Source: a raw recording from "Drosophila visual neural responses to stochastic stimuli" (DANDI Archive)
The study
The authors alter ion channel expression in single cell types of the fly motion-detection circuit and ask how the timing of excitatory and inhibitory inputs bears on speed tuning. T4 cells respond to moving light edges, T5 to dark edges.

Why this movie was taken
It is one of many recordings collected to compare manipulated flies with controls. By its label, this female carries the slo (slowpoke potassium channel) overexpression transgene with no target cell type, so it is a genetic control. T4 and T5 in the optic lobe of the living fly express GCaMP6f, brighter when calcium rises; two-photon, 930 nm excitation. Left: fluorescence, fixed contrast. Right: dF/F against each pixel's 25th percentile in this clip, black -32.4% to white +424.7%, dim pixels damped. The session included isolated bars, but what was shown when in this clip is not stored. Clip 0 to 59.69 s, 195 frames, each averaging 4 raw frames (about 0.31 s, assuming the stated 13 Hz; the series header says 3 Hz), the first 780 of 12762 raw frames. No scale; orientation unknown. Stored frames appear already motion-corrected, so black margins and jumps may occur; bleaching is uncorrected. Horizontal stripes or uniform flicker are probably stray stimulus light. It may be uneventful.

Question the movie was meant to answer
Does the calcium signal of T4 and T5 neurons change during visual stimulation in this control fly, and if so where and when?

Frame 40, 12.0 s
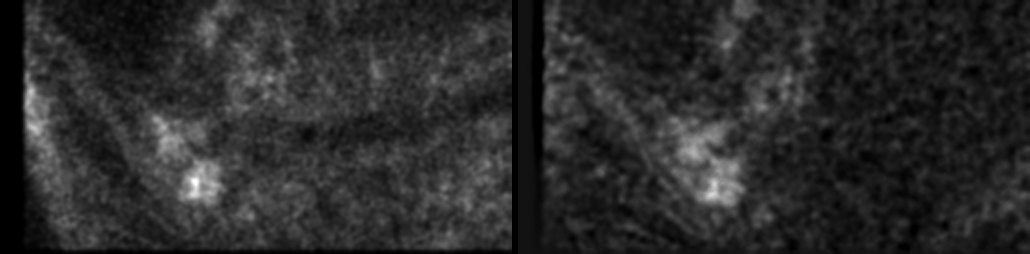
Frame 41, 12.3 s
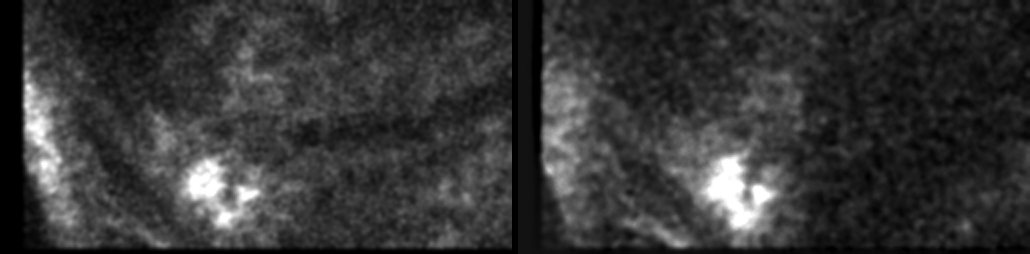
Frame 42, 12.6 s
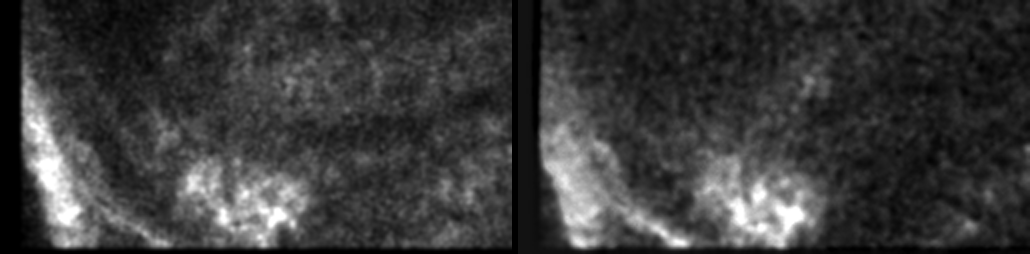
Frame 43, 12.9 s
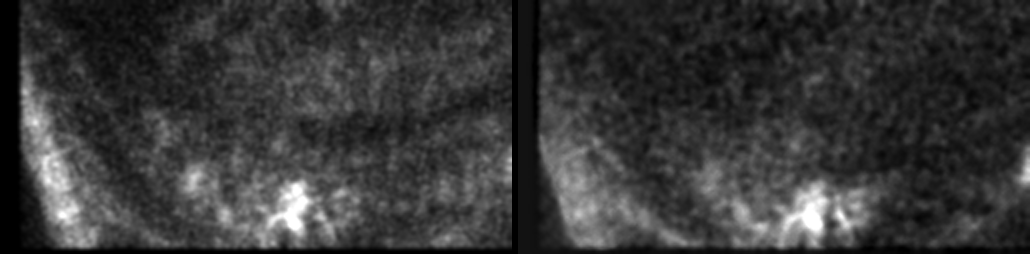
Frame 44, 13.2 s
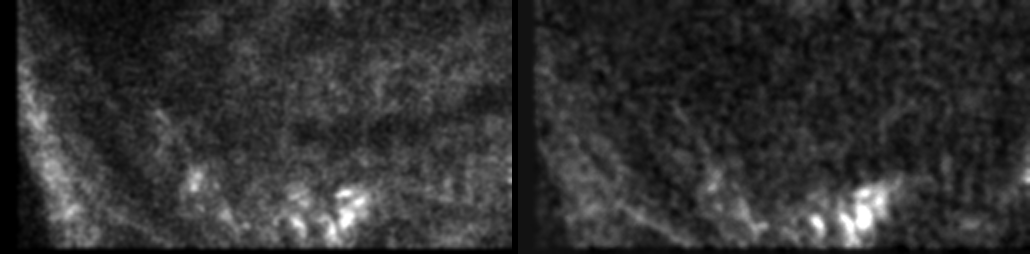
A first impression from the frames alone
Opposite sweeps replay the same sites in reversed order, with the far end out of sequence. Seen: around the first wave the order is far-end core (8.9-10.5 s), processes beside the gap (12.0 s), then mid-neuropil (13.5 s). The second follows the same order (21.5-24.6, about 24.3, then 25.2-26.2 s). Around the third wave it is mid-neuropil (33.8 s), gap (35.1 s), then far-end core (36.9-38.2 s). This is a mirror-like time reversal, yet the far-end core lies beyond mid-neuropil, not beyond the gap. Inference: one edge may cross a visual map that is folded or discontinuous in this oblique plane, or the far-end core may be a different layer or neuropil with its own map. Treating the far-end responses as separate local stimuli would miss this. The third wave also starts at the far end at 32.9 s, mainly across the lane, so two groups with different receptive fields probably share that end.

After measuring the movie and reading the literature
Out-of-order far-end response is probably separate
In one control fly's motion-detecting neurons, calcium waves run one way twice and then back twice, and the end of the tissue that seemed to respond out of order also brightens in its proper turn in all four waves, so its extra response may well belong to a different stimulus rather than to a fold in the visual map.

What cannot be settled comes first. The stimulus log is not stored and the receptive fields cannot be mapped from this clip, so the cause of the far-end response is untested.

T4 and T5 terminals form maps of the visual field, with opposite preferred directions in adjacent layers (PMC8769539). A moving edge should send a wave along one layer, and the opposite edge a reversed wave along its neighbour. The first reader saw such waves, and a far-end cluster firing at the wrong place in the order, and proposed a folded map.

The timing is real: core 9-11 s, forward wave 12-14 s; core 21.5-25 s, forward wave 24.3-26.2 s; reverse wave 33.2-35.2 s, core 37-38.4 s. In blocks 1 and 3, 97% of 10,433 pixels fit a mirror of one another. Movement is below a pixel.

Three points change the meaning. A fourth, reverse wave at 45.3 s was missed. The waves do not replay the same mid-neuropil sites: the two forward waves run about 44 px below the gap line, the two reverse waves about 22 px. And the far end is not only out of order. Lines fitted to the waves elsewhere predict when the core should fire, and it has a peak within 0.45 s in 4 of 4 waves; 412 to 567 of 808 pixels show it singly, against 0-2 at control times. For waves 1 and 4 this peak is no stronger than in the surround, so scattered light or neighbouring cells could supply it. The area therefore follows the map; that the same cells fire twice is not shown.

The mirror fails in the second pair: only 0.17-0.24 dF/F after wave 4. In 5 of 5 other movies there is an early response too, but in different places, and its pattern returns after about 48.6-49.2 s. The mirrored core itself is in 0 of 5. A programme with a second edge per block, perhaps eight six-second epochs, fits these facts; this is inferred, with support only from other groups' protocols. Against it, core events are 13.3 s apart rather than 12.15 s, this movie's best whole-frame lag is 13.5 s, and a core peak at 24.3 s is unexplained.

The raw data were averaged four frames at a time (0.31 s), smoothed by a pixel, and cut to the first minute of about sixteen. Averaging cannot create a 3 s disorder, but a single plane and large pixels can merge layers or cells into one double-peaked signal, and the excerpt gives only one full cycle. The source paper could not be opened. What remains is ordinary direction-separated retinotopic waves, plus a far-end response best, but not securely, assigned to another stimulus.

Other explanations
(a) One edge per block crossing a folded or discontinuous map, about 0.15. For: mirror timing in blocks 1 and 3, including the core; the in-order core signal could be scatter. Against: mirror missing after wave 4 (2-4 SD), not seen in 0 of 5 others, and the surround of the core follows the ordinary order. A reversed second edge gives the same mirror.
(b) One edge per block, with two overlapping cell groups at the far end (another layer or neuropil with its own map), about 0.2. For: double peaks in mixed pixels; the first reader's own second option. Against: the missing fourth core; early responses in whole lanes or at the near end in other flies.
(c) Movement, scatter, display or spontaneous activity as the whole cause, about 0.05. Against: shifts at most 0.9 px, events tens of SD, shared clock in six movies. The 26-32 s band plateau and the 28-33 s activity in rec_15983126 stay unexplained.

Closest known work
Nearest: PMC8769539 (passages opened). Same: retinotopic T4/T5 terminals in lobula plate layers, opposite tuning in adjacent layers, ON/OFF edges in four or eight directions. Differs: receptive fields measured there; no account of this far-end timing. What is left as new is only the description of this clip's far-end double timing, whose cause is untested.
PMC13211874 (passages opened): recordings always start with ON/OFF edges in four directions; other laboratory and aim.
PMC6797552 (passages opened): antero-posterior inversion between medulla and lobula, not between medulla and lobula plate; order reversal between neuropils, not a jump within one.
PMC12488493 (passages opened): retinotopic eye-to-brain mapping of T4; no fold in the passages read.
PMC5047565 (passages opened): direction-dependent regions of the lobula plate; gratings, not edges.

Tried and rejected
Registration: at most 0.9 px. Pixelwise mirror test in six movies: supports a mirror in this movie's blocks 1/3 and in rec_15982836 (97% each), but fails for the core in blocks 2/4 and does not separate one edge from two reversed edges. Drift within the core, to tell fold from jump: inconclusive, r 0.26, 0.52, 0.82. Double peaks: quiet counts 0-11 in three movies but 43-276 in three noisier ones, so rec_15982624 is weak evidence. Surround subtraction: did not secure the in-order core peak for waves 1 and 4. Whole-frame lag in this movie did not give 48.6 s. Position-time correlation of wave 2 here is 0.0 over the whole frame because the core is included; the lane fit excluding it is clean, residual 0.10 s. A wave-specific literature search found no folded-map report.

